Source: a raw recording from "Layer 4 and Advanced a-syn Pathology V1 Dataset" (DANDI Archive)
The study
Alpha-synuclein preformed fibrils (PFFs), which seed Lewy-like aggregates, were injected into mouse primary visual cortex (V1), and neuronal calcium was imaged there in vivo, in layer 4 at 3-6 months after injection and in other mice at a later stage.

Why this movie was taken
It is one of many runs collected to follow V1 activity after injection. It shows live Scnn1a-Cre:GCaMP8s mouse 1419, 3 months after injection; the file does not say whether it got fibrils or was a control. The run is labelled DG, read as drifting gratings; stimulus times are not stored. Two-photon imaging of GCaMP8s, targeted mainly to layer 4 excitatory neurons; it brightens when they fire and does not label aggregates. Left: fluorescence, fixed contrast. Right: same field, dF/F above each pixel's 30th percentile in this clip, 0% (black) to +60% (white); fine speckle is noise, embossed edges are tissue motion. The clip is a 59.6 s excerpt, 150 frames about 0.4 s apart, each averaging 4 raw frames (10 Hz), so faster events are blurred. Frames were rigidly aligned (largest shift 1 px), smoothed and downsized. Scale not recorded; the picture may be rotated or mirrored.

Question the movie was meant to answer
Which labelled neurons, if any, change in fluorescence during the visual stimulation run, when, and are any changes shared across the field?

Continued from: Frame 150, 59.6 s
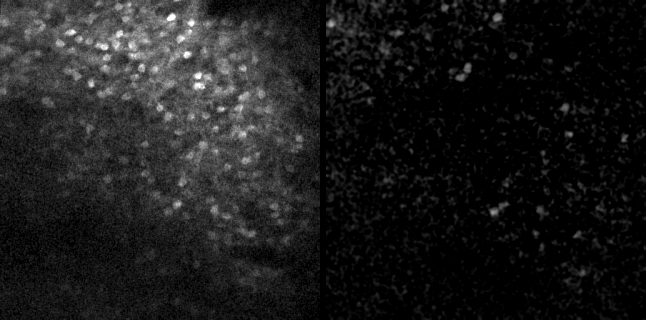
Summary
Layer 4 excitatory neurons combine thalamic input with recurrent excitation and inhibition; GCaMP8s reports the resulting calcium. Here, the labelled network alternates between near silence and short shared episodes, with different neurons leading. Diffuse neuropil rises accompany selective somatic firing at 1.6, 4.4, 7.2-8.8, 10.0, 12.4, 13.6, 16.4-17.6, 19.2-20.4, 21.6 and 23.6-24.4 s, then after a lull at 28.8-30.4, 31.6, 33.6, 35.2, 37.6, 41.6, 44.4, 47.2-49.2 and 51.2-53.6 s. A weaker, regional rise follows at 57.2 s. The broad early rises up to 12.4 s come 2.4-2.8 s apart; later ones keep no fixed interval.

Between episodes, some cells fire without the population: an edge neuron at 15.2-16.0 s and a mid-band neuron at 32.8 s. A notch neuron starts with a shared rise at 49.2 s and stays bright through the silence that follows. Most responses fade within one to a few frames, consistent with brief spiking and calcium clearance; some last longer, probably through repeated firing. The clip ends quiet, with a few neighbouring cells active at 59.6 s. Common input probably engages the network while tuning, local connections and state select who fires, but the movie does not test this.

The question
Partly answered. Dozens of scattered neurons change fluorescence, usually a few strongly at a time. The frames at 18.0, 32.8 and 39.2 s show distinct active somata against quiet neuropil, and most identities differ from those at 0.0 and 59.6 s. Shared changes also occur: neuropil and scattered somata rise together, most strongly at 24.4 s (about 27% above the quiet level), 33.6 s (25%), 37.6 s (21%) and 44.4 s (20%). In these, bright somata keep or gain contrast, and the dark spots checked at 24.4, 33.6 and 44.4 s lie on bright cell bodies that changed little, so a loss of focus does not explain the rises; small sideways shifts account for some thin edges and streaks. In the same field during a spontaneous excerpt, shared rises also occur but reach only about 11%, against 24% in another gratings excerpt. That hints that visual stimulation strengthens them, but arousal was not matched. Without stimulus times or locomotion and pupil records, no rise can be assigned to gratings rather than arousal or spontaneous activity. Treatment is unknown, so fibril effects cannot be judged.

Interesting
1. One dim-zone margin neuron recurs: the leading soma of the pair at 17.6-18.0 s occupies the same place as the bright margin cell at 37.6-39.2 s, which returns at 41.6 s with two earlier partners. This could reflect shared tuning or an ensemble. Fairly sure for the cell, unsure for the ensemble. Test repeat reliability against grating direction and shuffled data.

2. Adjacent neurons sometimes fire together (21.6, 59.6 s) and sometimes separately (13.6, 17.6 s). They may share some input while differing in tuning or inhibition. Fairly sure of the timing, unsure of the cause. Test with faster imaging, neuropil subtraction and paired recordings or two-photon optogenetics.

3. Two touching somata are among the brightest at rest, yet both still respond. One reaches the display ceiling at 1.6-2.4 s while its neighbour stays near the neuropil level; the neighbour dominates from 48.4 s while the first does not; both rise at 4.4 and 7.6 s. Their resting brightness therefore does not mean saturation or inactivity. Higher indicator expression or raised resting calcium could explain it; a pathological cause is only a guess. Test with a calcium-independent reference, lifetime imaging and later phospho-alpha-synuclein staining.

